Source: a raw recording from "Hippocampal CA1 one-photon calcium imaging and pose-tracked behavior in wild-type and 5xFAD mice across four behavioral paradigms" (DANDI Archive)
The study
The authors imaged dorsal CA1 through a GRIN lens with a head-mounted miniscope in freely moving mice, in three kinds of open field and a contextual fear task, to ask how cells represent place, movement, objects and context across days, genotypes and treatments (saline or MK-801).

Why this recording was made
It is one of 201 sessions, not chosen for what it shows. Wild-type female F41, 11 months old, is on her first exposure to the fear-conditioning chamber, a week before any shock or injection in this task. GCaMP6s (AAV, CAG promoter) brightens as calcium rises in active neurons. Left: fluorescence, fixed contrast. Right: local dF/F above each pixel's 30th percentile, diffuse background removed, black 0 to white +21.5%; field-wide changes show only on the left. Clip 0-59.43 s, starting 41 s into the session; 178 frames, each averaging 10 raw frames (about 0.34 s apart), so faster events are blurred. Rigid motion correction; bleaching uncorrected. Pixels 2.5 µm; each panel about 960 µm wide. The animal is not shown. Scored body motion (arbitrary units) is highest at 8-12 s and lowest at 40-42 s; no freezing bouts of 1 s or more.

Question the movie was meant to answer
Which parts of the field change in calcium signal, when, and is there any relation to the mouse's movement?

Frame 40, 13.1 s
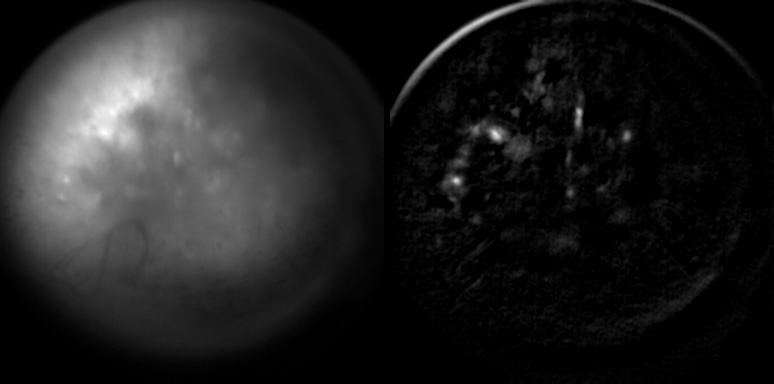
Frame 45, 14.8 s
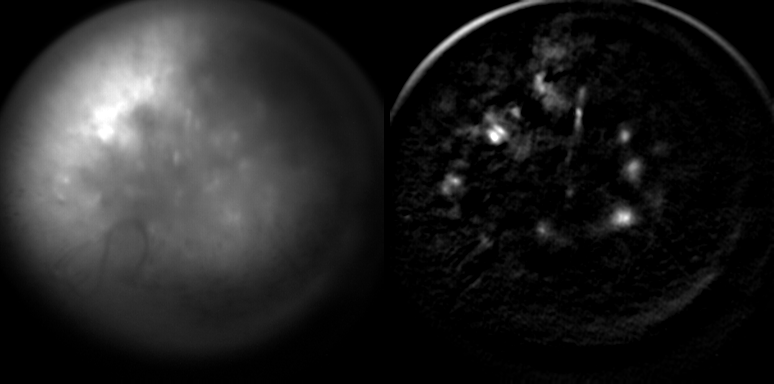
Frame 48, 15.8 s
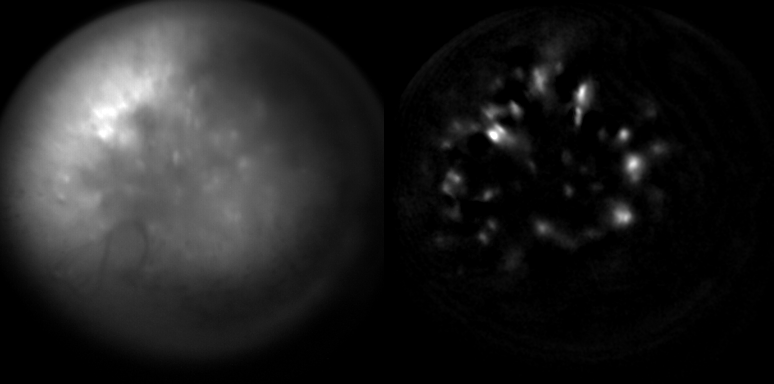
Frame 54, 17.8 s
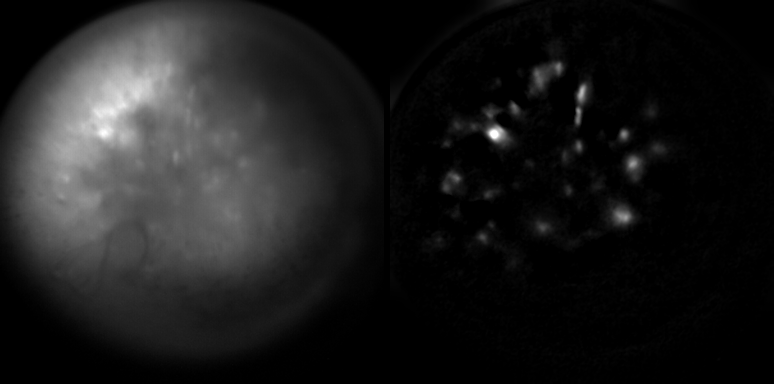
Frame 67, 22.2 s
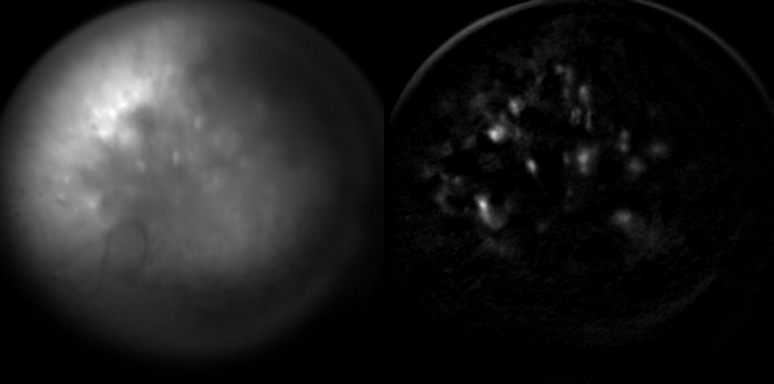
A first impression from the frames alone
Field-wide rises are preceded or accompanied by the same-direction tissue displacement. A strong rim arc, always on the same upper side, appears at about 13-15, 21.8-22.2, 38.9-40.6, 49-51.4 and 57.4-58.1 s. Each episode is tied to a field-wide rise: peaks of 11, 18, 14 and 11%, then about 7%. In the second and third rises the arc weakens while fluorescence still climbs, so displacement does not simply equal brightness. The notes treat the arc as a nuisance. It may instead mark a repeated body event, such as rearing, a head turn or bracing, that shifts the brain and coincides with shared input to CA1. Such a posture could score low on body motion, which would also explain the apparent link with pauses. The competing reading is a focal-depth or blood-volume change that brightens the field without neural calcium.

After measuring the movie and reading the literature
CA1 brightens with and after one-way tissue shifts
In this one-minute recording, all four large brightenings of the hippocampal image come with a slip of the tissue of up to 10 micrometres in the same direction, and newly active cells remain lit after the tissue has returned, but the body action behind it is unseen and only one of five other movies clearly shows the same thing.

A freely moving mouse is in a new chamber while dorsal CA1 is filmed through a lens. What cannot be tested comes first: the animal is not shown, rearing scores and the full session were not supplied, and there is no calcium-insensitive channel. The cause is therefore unknown.

What is seen: 4 of 4 large field-wide rises (11.5-18.5%) and a small fifth come with a slip of the tissue in one direction, up to 10 µm. Five of six slips lead to a rise of 7% or more; the two opposite slips lead to none. The rim arc is a true displacement gauge: a fit that ignores brightness recovers known shifts and reports none for pure brightening.

Brightness follows displacement through a slow forward filter (R2 0.58), better than instantly (0.32) or backward (0.07), and this survives leaving out any one rise. Within single rises the forward filter wins in 3 of 4; rise 3 fits instant tracking better. Rise 2 is the cleanest case, peaking after the tissue has returned.

Are cells involved? I compared frames before and after each slip with the tissue in the same place. In 4 of 4 rises, 9-16 of 62 ROIs stepped up, more than in any quiet window (maximum 5-6; windows overlap). But 3-10 stepped down, and rise 4 has no net gain. So cell recruitment accompanies the slips; how much of the field-wide glow is calcium is not settled. Rises 3 and 4 fade in 0.7-1.0 s as the slip ends, and the glow reaches dark margins, so a focus change probably contributes.

Generality is poor. F32 repeats it clearly, F36 weakly; F26, F19 and F41's own open field do not. Across those five movies 11 of 23 peaks follow such a shift, with about 7 expected by chance. F26 swings repeatedly without matching rises, while F36 and F19 brighten without slips. Body motion is weakly negative with brightness here but positive in F36, F32 and the open field, so the proposed link with pauses does not generalise.

Averaging blurs order below 0.34 s but cannot create a lag of about a second; the excerpt could exaggerate regularity.

Rearing is known to engage the hippocampus (PMC10105745), and movement is known to create false one-photon transients (PMC9265215). The record describes no such link. What is left as new is narrow: a one-direction slip marking a CA1 population rise in one mouse, probably two. Full-session correction vectors against the authors' rearing scores, and a red reference channel as in PMC12219470, would decide it.

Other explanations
1. Axial shift or focus change without calcium: about 25% as main cause, likely a share of rises 3 and 4. For: rise 3 instantaneous; fast falls; vessel contrast 0.93-0.94 in rises 1 and 3; vertical residual scaling -0.3 to -0.6% per 100 px in rises 1, 3, 4. Against: vessel contrast 1.04 and 1.12 in rises 4 and 2; contrast v F r=0.14; rise 2 peaks with no shift; cells remain stepped up after return.
2. Blood-volume change: about 10%. For: seconds-long and field-wide. Against: up to 18.5% with differing cell sets. No reference channel, so not excluded.
3. Brightness-biased registration: under 3%. Gain control gives zero shift; tissue residual under 0.1 px SD.
4. Chance coincidence: about 8%. For: one minute, five episodes, 41% chance per peak, no clear repeat in 4 of 5 movies. Against: circular-shift and phase-surrogate tests (0 of 148, 0 of 2000).

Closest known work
Nearest opened: PMC10105745. Rats; silencing dorsal hippocampus during rears impairs spatial memory; it reviews stronger theta and a dentate sink during rearing. Same: hippocampus engaged in an upright pause. Differs: no calcium, no displacement, and rearing is not scored here.
PMC9265215 (opened): movement makes false transients in one-photon head-mounted imaging. Same: movement-linked signal. Differs: here cells stay up after the tissue returns.
PMC13400744 (opened): CA1 place cells raise firing at active-immobility onset, head-fixed. Differs: no tissue shift or field-wide signal in the passages read.
PMC12219470 (opened): two-colour CA1 miniscope with static dTomato, the missing control.
PMC8970296 (opened): no matching passage. PMC7318612 (not opened): z-motion artefact in behaving mice.
Left as new: only the one-direction slip as a timing marker for a CA1 population rise, in one mouse clearly and a second probably. I did not find this in ten searches, which cannot prove absence.

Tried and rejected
Arc as brightness side effect: rejected. Lateral vignetting: at most 0.2%. Magnification: below 0.7% per 100 px. First cell-overlap estimate discarded because one edge ROI followed displacement; the second discarded as evidence of persistence because its post windows overlapped the shift; displacement-matched version kept. Body motion as a general driver: opposite sign in other movies. Two-axis instantaneous fits not used as evidence: they pass where events do not match. 
COULD PROCESSING MAKE IT? Averaging 10 raw frames blurs within 0.34 s and hides order below that, but does not make a 1-1.5 s lag. Rigid correction makes the arc by moving the rim; that is why the arc is only a displacement gauge. The right panel's background removal cannot create the rise, measured on the left panel. The one-minute excerpt may overstate how regular the pairing is; this is untested.

